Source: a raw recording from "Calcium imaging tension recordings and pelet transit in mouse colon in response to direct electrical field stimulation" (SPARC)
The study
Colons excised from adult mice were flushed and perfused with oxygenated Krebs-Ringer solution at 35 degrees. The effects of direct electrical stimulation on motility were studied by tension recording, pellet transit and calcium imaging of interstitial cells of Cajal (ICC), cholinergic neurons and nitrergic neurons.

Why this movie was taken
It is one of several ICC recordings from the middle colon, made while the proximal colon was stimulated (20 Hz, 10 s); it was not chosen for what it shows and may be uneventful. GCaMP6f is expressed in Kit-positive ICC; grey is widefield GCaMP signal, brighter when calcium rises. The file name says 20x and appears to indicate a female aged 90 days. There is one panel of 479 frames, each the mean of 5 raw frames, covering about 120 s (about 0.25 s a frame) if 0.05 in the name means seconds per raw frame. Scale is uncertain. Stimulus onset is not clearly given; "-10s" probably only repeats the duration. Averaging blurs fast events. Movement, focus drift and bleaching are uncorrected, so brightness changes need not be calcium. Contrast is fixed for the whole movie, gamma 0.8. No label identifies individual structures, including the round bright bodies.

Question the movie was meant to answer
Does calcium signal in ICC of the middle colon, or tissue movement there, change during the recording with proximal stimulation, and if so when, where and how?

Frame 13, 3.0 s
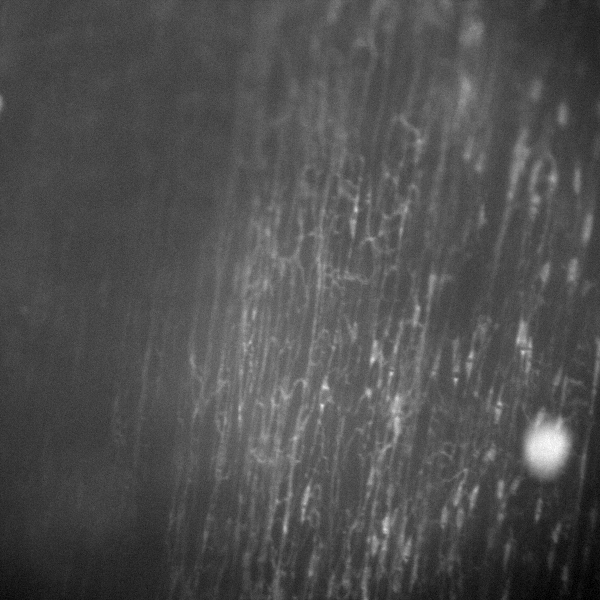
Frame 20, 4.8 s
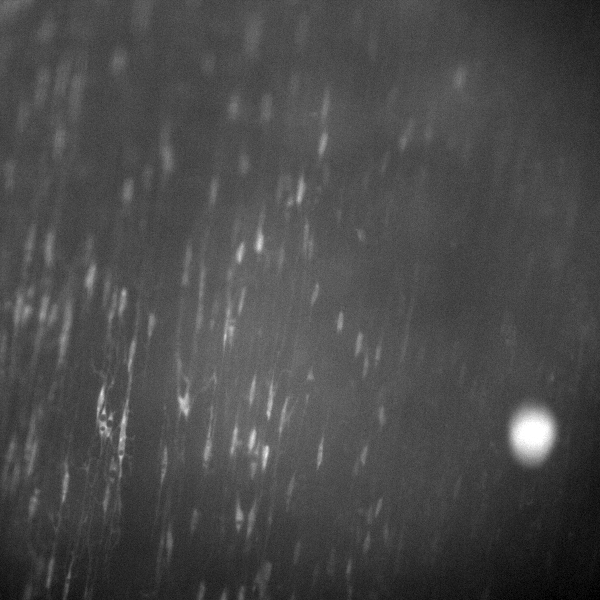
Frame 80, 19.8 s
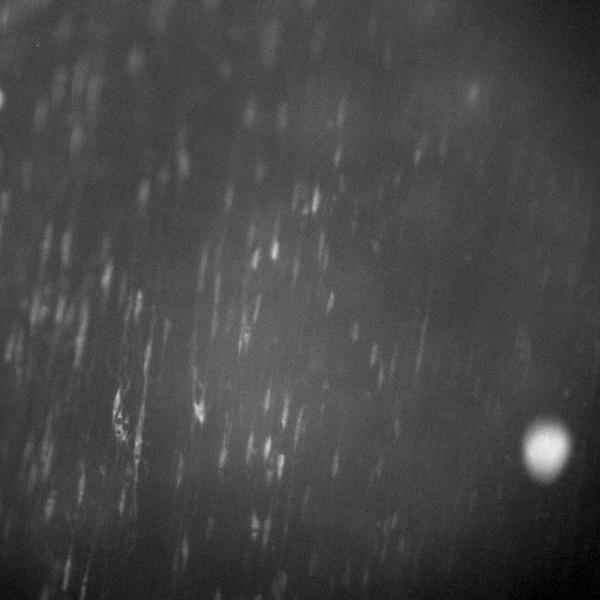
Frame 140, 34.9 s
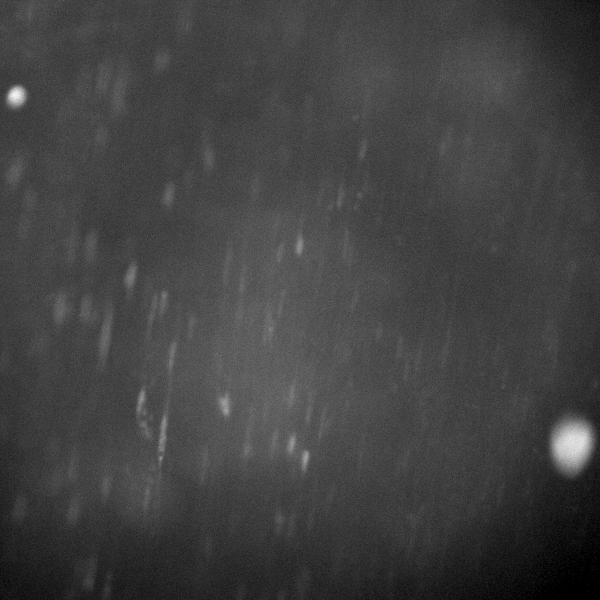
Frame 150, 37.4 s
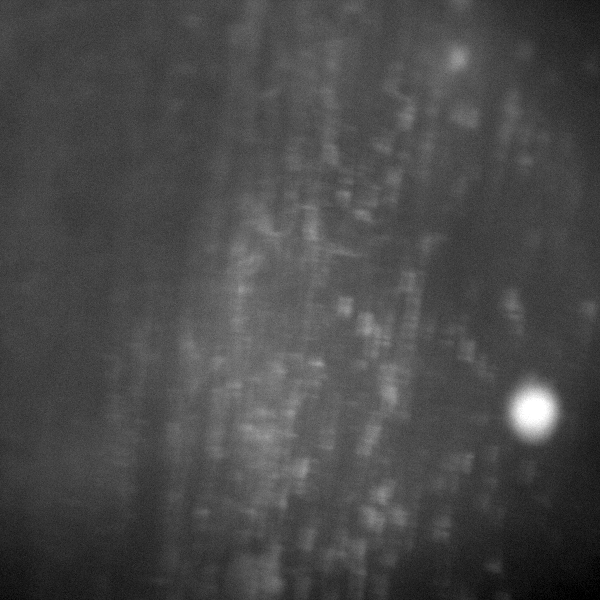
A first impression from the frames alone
Mesh and thin processes fire before spindle bodies and clear sooner, wave after wave. The notes measured processes leading spindle bodies by about 0.6-0.7 s and staying bright under 1 s, against about 1.5 s for the bodies. The sheets agree: mesh with few filled bodies at the front (6.8, 17.1, 27.4 s), isolated bodies behind it (4.8, 20.3, 102.7 s). Sharp bodies without mesh at 102.7 s argue against focus as the explanation. Inference: either calcium starts in processes and fills bodies later, or a leading mesh ICC class drives a following spindle class. The second would be a two-stage relay within one wave.

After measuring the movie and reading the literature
Pacemaker cell bodies light up after their processes
In calcium waves crossing the mouse colon's pacemaker cells, thin processes usually light up about a quarter to a third of a second before the brighter, thicker cell bodies they appear to join, perhaps simply because a thick body fills and empties more slowly, though the cause was not tested.

Tests that came out against or could not be run come first. No experiment here tests cause: the unaveraged frames, confocal layers, a nuclear marker and drugs are missing. Bodies barely brighter than their branches show no lag (later in 22 of 41 in the main movie, 25 of 49 elsewhere). Single traces fit a pure delay more often than a linear filter (filter better in 138 of 383).

What is seen is nevertheless consistent. Interstitial cells of Cajal fire 27 waves in two minutes. At each front examined closely a mesh of thin processes lights first, spindle bodies fill behind it, and bodies are the last thing visible. Following branches out of individual bodies after motion registration, the body reached half-rise later in 219 of 259 branches, by a median of 0.24-0.38 s in four waves. Falls are later in 205 of 257. Near and far parts of a branch differ by no more than 0.07 s. The first reader's 0.6-0.7 s is too large: 40 of 259 exceed 0.6 s. Nor are processes notably brief; both signals last about 1.3-1.5 s, shifted in time.

Three other Kit-GCaMP6f movies agree, 219 of 276 branches in seven waves, including two waves travelling the opposite way. A body's lag repeats between waves (rho about 0.85). It survives removal of the background correction, and body width hardly changes through a wave. Frame averaging affects both structures alike; widefield overlap remains the main imaging doubt.

The likeliest cause, inferred, is that a thick body with little membrane per volume fills and empties slowly. In the main movie the lag grows with body area in four of four waves, also with brightness held constant. Elsewhere area matters in only two of seven waves, and brightness is the better predictor. A filter reproduces the averaged trace, but that average flatters it; with an assumed nonlinear sensor it beats delay in 100 of 154 branches. I put this explanation at about 60%. An active relay into the soma, or mesh cells driving spindle cells, together keep about 25%; one group of lags suffices in eight of eleven waves, but tracing in widefield cannot prove attachment.

The probable companion paper gives ICC transients as region averages, with no such comparison in the passages read. Neurons show the same order, dendrite, then soma, then nucleus, on a similar time scale, and colonic ICC waves are known to be built from several firing sites. What is left as new is the measured lag in ICC: a new case of a familiar kind.

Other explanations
1. Active spread from processes into the soma within one cell (about 15%). For: pure delay fits most single branches better than linear filtering. Against: little gradient along about 20 px of process.
2. Two cell classes, mesh ICC driving spindle ICC (about 10%). For: widefield overlay means tracing cannot prove attachment; lags spread from about 0 to 0.8 s; two-component fit preferred in 3 of 11 waves; dim bodies without lag could be a separate class. Against: one component suffices in 8 of 11 waves; early branches appear continuous with late bodies; area dependence in the main movie.
3. Overlap, focus or movement (about 8%). For: dim bodies do not lag, so overlap shapes the measured size. Against as sole cause: stable body width in 3 waves, lag without background subtraction, mean shifts under 10 px in frames 66-104, both travel directions.
4. Other, including regional sensor or buffering differences (about 7%).
Brightness alone does not explain it: each trace is normalised to its own peak. It does explain the exaggerated gap seen by eye, because dim processes fade below visibility first.

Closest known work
Nearest in kind: PMC9795003 (opened), cultured hippocampal neurons, Fura-2: calcium rises first in dendrites, then sub-membrane, centre, nucleus, with delays of tenths of a second up to 1 s. Same order and time scale; different cell and stimulus.
Nearest in tissue: PMC7806270 (opened), ICC-SM of mouse proximal colon, Kit-GCaMP6f: propagating waves at about 15/min, about 2 s transients, 5-12 firing sites per cell, most active in the first about 256 ms. Passages read give no process-body lag; isolated submucosa, confocal.
PMC11937701 (opened in part): same preparation, ROI-averaged ICC traces.
PMC7316801 (opened in part): two ICC-IM classes in anal sphincter; different synchrony and drug sensitivity, no relay lag in passages read.
PMC2034355 (not opened; abstract opening only): calcium kinetics in spines and dendrites; a lead only.
Left as new: a measured process-to-body lag of about 0.25-0.4 s in most traced ICC in colon.

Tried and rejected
First segmentation counted process junctions as bodies (lag about 0.2 s); replaced by area/shape selection and traced branches. The averaged-trace fit overstated filtering, because averaging different delays imitates a filter; per-branch fits went against it and a nonlinear sensor was then tried post hoc. My first draft gave 6-11% of branches above 0.6 s; that came from two waves, and the four-wave count is 40 of 259. Checks failed or returned nothing. Wave 22_0520 frame 452 has a steep, poorly constrained arrival surface. Stimulus dependence not tested: onset unknown, though the lag is present in the first wave measured (frames 7-24).
RAW DATA: the 5-frame mean treats processes and bodies alike, so it should not create a one-sided lag, but its 0.25 s step is as long as the lag and single-branch values rest on interpolation. Fixed contrast and gamma do not produce it. Widefield projection can merge layers; this is the one remaining way the imaging could shape the result.

